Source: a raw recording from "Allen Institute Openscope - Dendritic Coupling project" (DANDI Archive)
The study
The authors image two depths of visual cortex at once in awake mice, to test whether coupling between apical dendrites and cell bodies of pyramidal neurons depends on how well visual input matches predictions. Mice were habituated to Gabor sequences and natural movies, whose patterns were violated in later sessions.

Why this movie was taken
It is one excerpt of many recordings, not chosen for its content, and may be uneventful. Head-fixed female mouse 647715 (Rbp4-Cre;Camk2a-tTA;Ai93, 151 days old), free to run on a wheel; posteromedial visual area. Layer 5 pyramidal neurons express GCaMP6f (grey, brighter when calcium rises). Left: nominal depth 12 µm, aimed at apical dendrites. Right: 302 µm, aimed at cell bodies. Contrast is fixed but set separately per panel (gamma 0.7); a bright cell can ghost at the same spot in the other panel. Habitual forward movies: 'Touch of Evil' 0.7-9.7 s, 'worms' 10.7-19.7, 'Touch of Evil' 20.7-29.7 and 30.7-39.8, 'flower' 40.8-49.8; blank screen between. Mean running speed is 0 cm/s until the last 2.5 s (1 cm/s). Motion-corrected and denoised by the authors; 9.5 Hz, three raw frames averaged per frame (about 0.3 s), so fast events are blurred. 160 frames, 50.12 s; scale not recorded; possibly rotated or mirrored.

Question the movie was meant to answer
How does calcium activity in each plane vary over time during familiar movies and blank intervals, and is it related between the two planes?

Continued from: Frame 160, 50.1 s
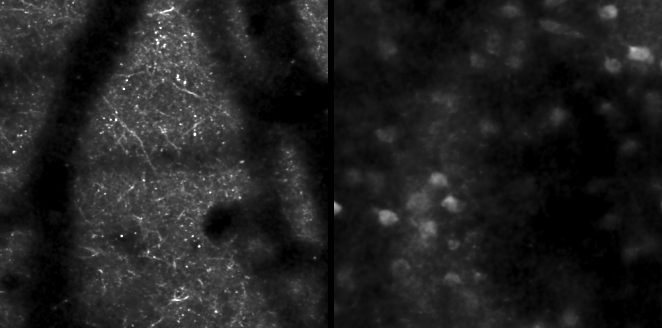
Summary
Layer 5 pyramidal neurons combine input near their somata with feedback arriving on apical tufts; in other work, back-propagating and dendritic spikes link these compartments. Here GCaMP6f shows sparse, shifting activity in both planes. A few somata rose just after the first 'Touch of Evil' began (0.9-1.3 s), then single cells fired in turn. Group events followed at 9.1-9.5 s, 13.2-13.9 s ('worms'), 30.3-30.9 s (blank into 'Touch of Evil') and 37.5 s, all including the right cell of the upper pair and its lower neighbour, with other members changing. The edge cell burst intensely at 33.4-34.0 s and a lower-left clump soma at 43.5 s. Superficial branches flashed briefly, notably at 3.5, 11.7, 13.6, 21.8, 26.5 and 32.8 s, while most of the mesh stayed steady. From about 43-45 s, before walking was recorded, fine structure in both planes changed and did not return, probably a small focal shift. It could explain some cells newly visible or dimmer at the end.

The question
The movie answers this partly. Activity clearly varies in both planes: brief events in a few cells or branches, during movies and blanks, with little broad response to later onsets. The three 'Touch of Evil' showings did not clearly repeat, so content alone does not fix the firing. The planes are related for particular cell and branch pairs. One branched dendrite flashed three times, each time in the same 0.3 s frame as the faint cell right of centre, and other branches flashed with single somata at 11.7 and 26.5 s. Somata also surged without any branch event (9.1-9.5, 35.9 s). This resembles the asymmetric coupling reported in primary visual cortex, where tuft events nearly always accompany somatic ones but many somatic events never reach the tuft (PMC6974354). Common input remains possible, tufts outside the field cannot be seen, and no dendrite was traced to its soma. Patches above the edge cell and its neighbour are ghosts. Because all movies were habitual, effects of violated predictions cannot be judged.

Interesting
The same branch, with one or both of two short segments, rose with the faint cell right of centre at 3.5, 21.4-21.8 and 32.5-32.8 s, and stayed flat when that cell fired as strongly at 35.9 s. The likeliest reading is one neuron whose bursts sometimes fail to invade its tuft; confidence is moderate. A short segment likewise flashed with the edge cell's bursts at 1.9 and 34.0 s, only weakly at 8.8 s and not at 18.9 s. Test: trace the dendrite through a z-stack, or fill the cell, then compare event timing at full frame rate.

The right cell of the upper pair, its lower neighbour and a top-edge soma rose together under different movies (9.1, 13.6, 37.5 s); the top-edge soma sat out 30.6 s. Different bottom-edge somata joined at 9.1 s and at 13.6, 30.6 and 37.5 s. The neighbour gained 25-34% as much as the brighter cell in group events but about 11% at 24.6 s, so spill cannot explain most of its signal. They could form a loose assembly sharing input or internal state; confidence is moderate. Test: shuffled correlations, many repeats and pupil tracking.

Separate superficial pieces can flash as a set while the rest of the mesh stays dark (three segments at 26.5 s, the bottom dendrites at 13.6 s), as expected if each set is one cell's tuft. That the events are real is fairly certain; whether dendritic spikes or back-propagating bursts cause them is not. Test: image traced tufts and trunks together while blocking NMDA receptors locally or silencing somata.

